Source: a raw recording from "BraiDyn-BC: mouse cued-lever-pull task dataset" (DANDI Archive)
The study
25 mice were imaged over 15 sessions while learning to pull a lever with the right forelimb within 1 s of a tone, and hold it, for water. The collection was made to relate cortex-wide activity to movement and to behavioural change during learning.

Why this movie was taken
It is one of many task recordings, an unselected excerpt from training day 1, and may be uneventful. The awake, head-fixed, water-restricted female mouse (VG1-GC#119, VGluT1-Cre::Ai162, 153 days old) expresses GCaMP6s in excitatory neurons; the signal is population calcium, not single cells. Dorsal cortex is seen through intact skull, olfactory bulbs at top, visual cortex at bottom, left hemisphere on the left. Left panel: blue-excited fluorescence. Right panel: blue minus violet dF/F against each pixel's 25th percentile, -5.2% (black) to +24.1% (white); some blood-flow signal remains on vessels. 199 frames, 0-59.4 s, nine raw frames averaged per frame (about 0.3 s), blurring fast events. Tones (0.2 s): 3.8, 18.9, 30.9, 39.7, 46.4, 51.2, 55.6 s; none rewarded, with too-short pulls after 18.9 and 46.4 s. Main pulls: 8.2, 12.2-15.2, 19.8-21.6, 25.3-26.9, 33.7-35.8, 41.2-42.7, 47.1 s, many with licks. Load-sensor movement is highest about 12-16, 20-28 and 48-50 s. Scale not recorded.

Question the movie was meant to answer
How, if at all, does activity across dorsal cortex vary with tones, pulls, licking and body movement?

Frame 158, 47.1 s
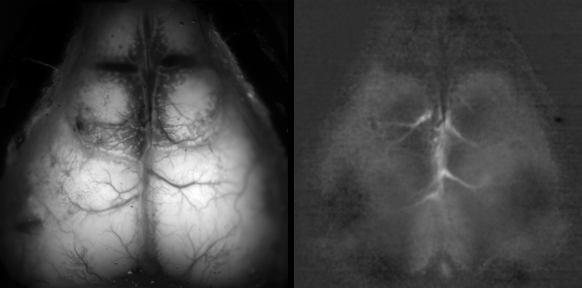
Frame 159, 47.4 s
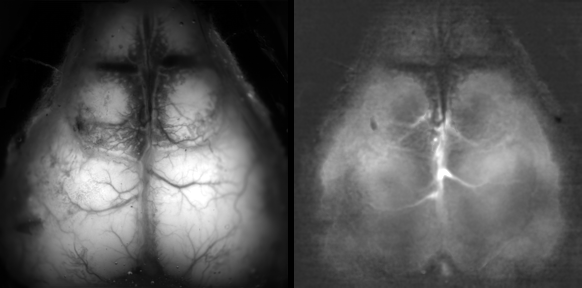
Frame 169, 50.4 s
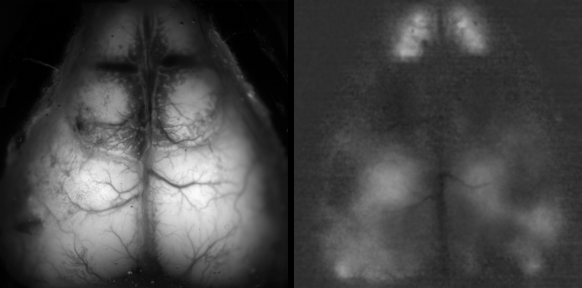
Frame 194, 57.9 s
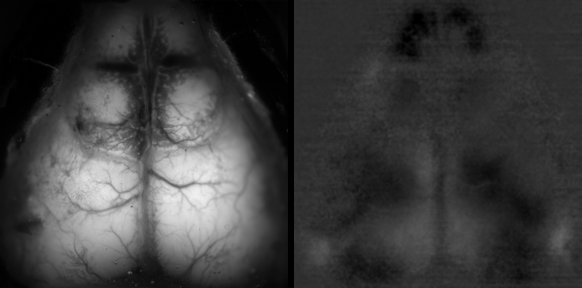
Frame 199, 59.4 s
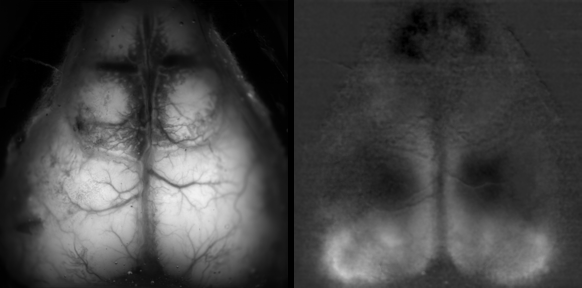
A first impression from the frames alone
Visual cortex switches on abruptly without a listed tone, pull, lick or body movement. Frames: posterior cortex goes from suppressed (57.9-58.5 s) to about 10-15% at 59.1-59.4 s. It is stronger on the left, and the lateral crescents are brighter than the middle. Parietal cortex stays below baseline, the bulbs stay low and the sinus stays dark. In most other broad rises somatosensory cortex leads and the sinus flares. Inference: rebound from suppression, an arousal or eye-state change, or unrecorded visual input. The crescents might be higher visual areas or one part of the visual-field map. Fine vessel edges also sharpen at 59.4 s, so a small postural or eye-related movement missed by the load sensor is possible.

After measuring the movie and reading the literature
Brief visual-cortex flares recur in lever-task mice
In a mouse sitting still in the dark, visual cortex on both sides brightened within about a third of a second with no recorded trigger; the calcium signal is real, similar flares occurred in three of five other recordings, and their cause is untested.

The tests that would identify a trigger could not be run: eye and face video, full sessions and EEG were not available. The cause is untested.

What is seen is firm. The mouse had been nearly still from 52 s (load 0.1 of average). Between 58.8 and 59.1 s left lateral visual cortex went from 0.3 to 14.8% and right from -1.8 to 10.6%, while parietal cortex and bulbs stayed low. Blue excitation carries the rise; estimated violet barely moves, and nothing is saturated or duplicated.

Could processing have made it? Nine-frame averaging blurs onset to about 0.3 s, so exact abruptness and order are unknown. The 25th-percentile baseline sets the zero and the look of 'suppression', but cannot create a 13-point step also present in the left-panel blue intensity. Violet subtraction adds at most about 1.5 points here. Registration left a step of about 0.13 px, worth only about 0.2%. The excerpt ends mid-event, hiding what followed.

That step sharpens vessel edges. Regional activity predicts such steps in 6 of 6 movies (R2 0.46-0.74), and frames were registered on blue, so activity-biased registration is likely, but a real small movement is not excluded.

The event is not isolated. A weaker rise with a similar map came at 55.8-56.4 s, just after a tone. Sixteen detections over six movies reduce to 11 clean ones: 1 here and 10 in three of five other movies, covering 3 of 4 mice. Two movies, 862 and this mouse on day 15 (753), gave none clean. In all 16, blue carried at least 71% of the rise.

Against a single simple account: retrosplenial cortex had already begun rising here and barely changed in some other flares; the bias to quiet periods is weak (p 0.042, uncorrected); some flares occur in active periods or shortly before licks. Pooled visual signal nevertheless does not rise before tones or licks.

The best reading, about 70%, is an ordinary spontaneous or eye/arousal-linked posterior activation. Darkness and shielding make visual input unlikely. Saccades can drive mouse V1 without retinal input (PMC9534749), but eye-movement bursts did not correlate with the similar occipital pattern in wakefulness in the nearest paper, PMC9653484. What remains new is only its occurrence in these few lever-task clips. The source passages read do not describe it. Aligning full-session flares with the deposited 100 Hz eye and face video is the decisive next test.

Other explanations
Percentages are rough, untested triggers may overlap with the leading class.
1. Displacement as the source of the signal: under 2%. 0.1 px predicts about 0.2%, not 10-15%. 
2. Small unrecorded face or body movement as trigger: about 20%. For: fine vessel edges sharpen and a step of about 0.1 px accompanies most flares. Against it as evidence: the same shift is predicted by regional activity in 6 of 6 movies (R2 0.46-0.74), and frames were registered on blue (NoRMCorre). Activity-biased registration is an inference; real movement correlated with activity would give the same regression. 
3. Visible light reaching the eyes: about 5%. Darkness and shielding argue against it; flat background excludes light into the camera, not a flash to the eyes. 
4. Tone expectation: about 7%. Next tone was due about 59.6-60.6 s (inference). Pooled visual signal is low, not raised, before tones. 
5. Coming lick or pull: about 10%. Some flares in other movies do precede licks within 0.2-1.5 s (751, 955, 875), but the pooled visual signal is below average before licks. 
6. Blood flow: about 3%. Too fast, blue-dominated; violet is only an estimate and shifts by up to 2.5 points in other flares. 
7. Tone response: unlikely here, last tone 3.5 s earlier; possible for the weaker 55.8 s rise. 
8. Sleep-like pattern: about 5%, no EEG/EMG. 
9. Aberrant epileptiform events: about 3%; authors report none.

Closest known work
Nearest: PMC9653484 (opened in passages). Same: widefield GCaMP6s, head-fixed mice, occipital-high/somatomotor-low pattern, also counted in wakefulness (REM-like to REM-opponent 1:3.2). Differs: EEG-scored sleep, no lever task; burst eye movements did not correlate with it in wakefulness. Left as new: only that 11 such flares are seen in lever-task clips in the dark.
PMC9534749 (opened in passages): saccades activate mouse V1 without retinal input, via pulvinar. Differs: electrophysiology with eye tracking, no cortex-wide map.
PMC10506534 (opened in passages): saccade-responsive neurons across visual areas, including on a grey screen. Differs: single cells, about 9% responsive, some suppressed.
PMC5883328 (opened in passages): arousal depolarises then hyperpolarises V1. Differs: voltage imaging; LM only hyperpolarised, which fits lateral-strong flares poorly.
PMC12894671 (not opened, abstract): 5 Hz bouts shared by visual and retrosplenial cortex; not resolvable at 0.3 s.

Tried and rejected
Whole-image phase correlation showed no motion beyond its 0.02 px step, but finer fitting found a shift; the first null was dropped. 
My earlier count of four repeating movies is reduced to three: 5 of 16 detections (955 at 37.8 and 53.1 s; 875 at 25.8 and 34.8 s; 862 at 52.5 s) failed the cleanliness test. 
Rebound from deep suppression: not general; the visual level before flares ranged from the 2nd to the 85th percentile at first-frame onsets. 
Pre-tone and pre-lick rises: pooled, circularly shifted test gave none in visual cortex; event counts are too few to test tone-locking of flares alone. 
The clean criterion was set after looking at the movies, and fixed ROIs were used without atlas registration. So the crescents cannot be assigned to V1 edge, higher visual areas or part of the visual-field map.

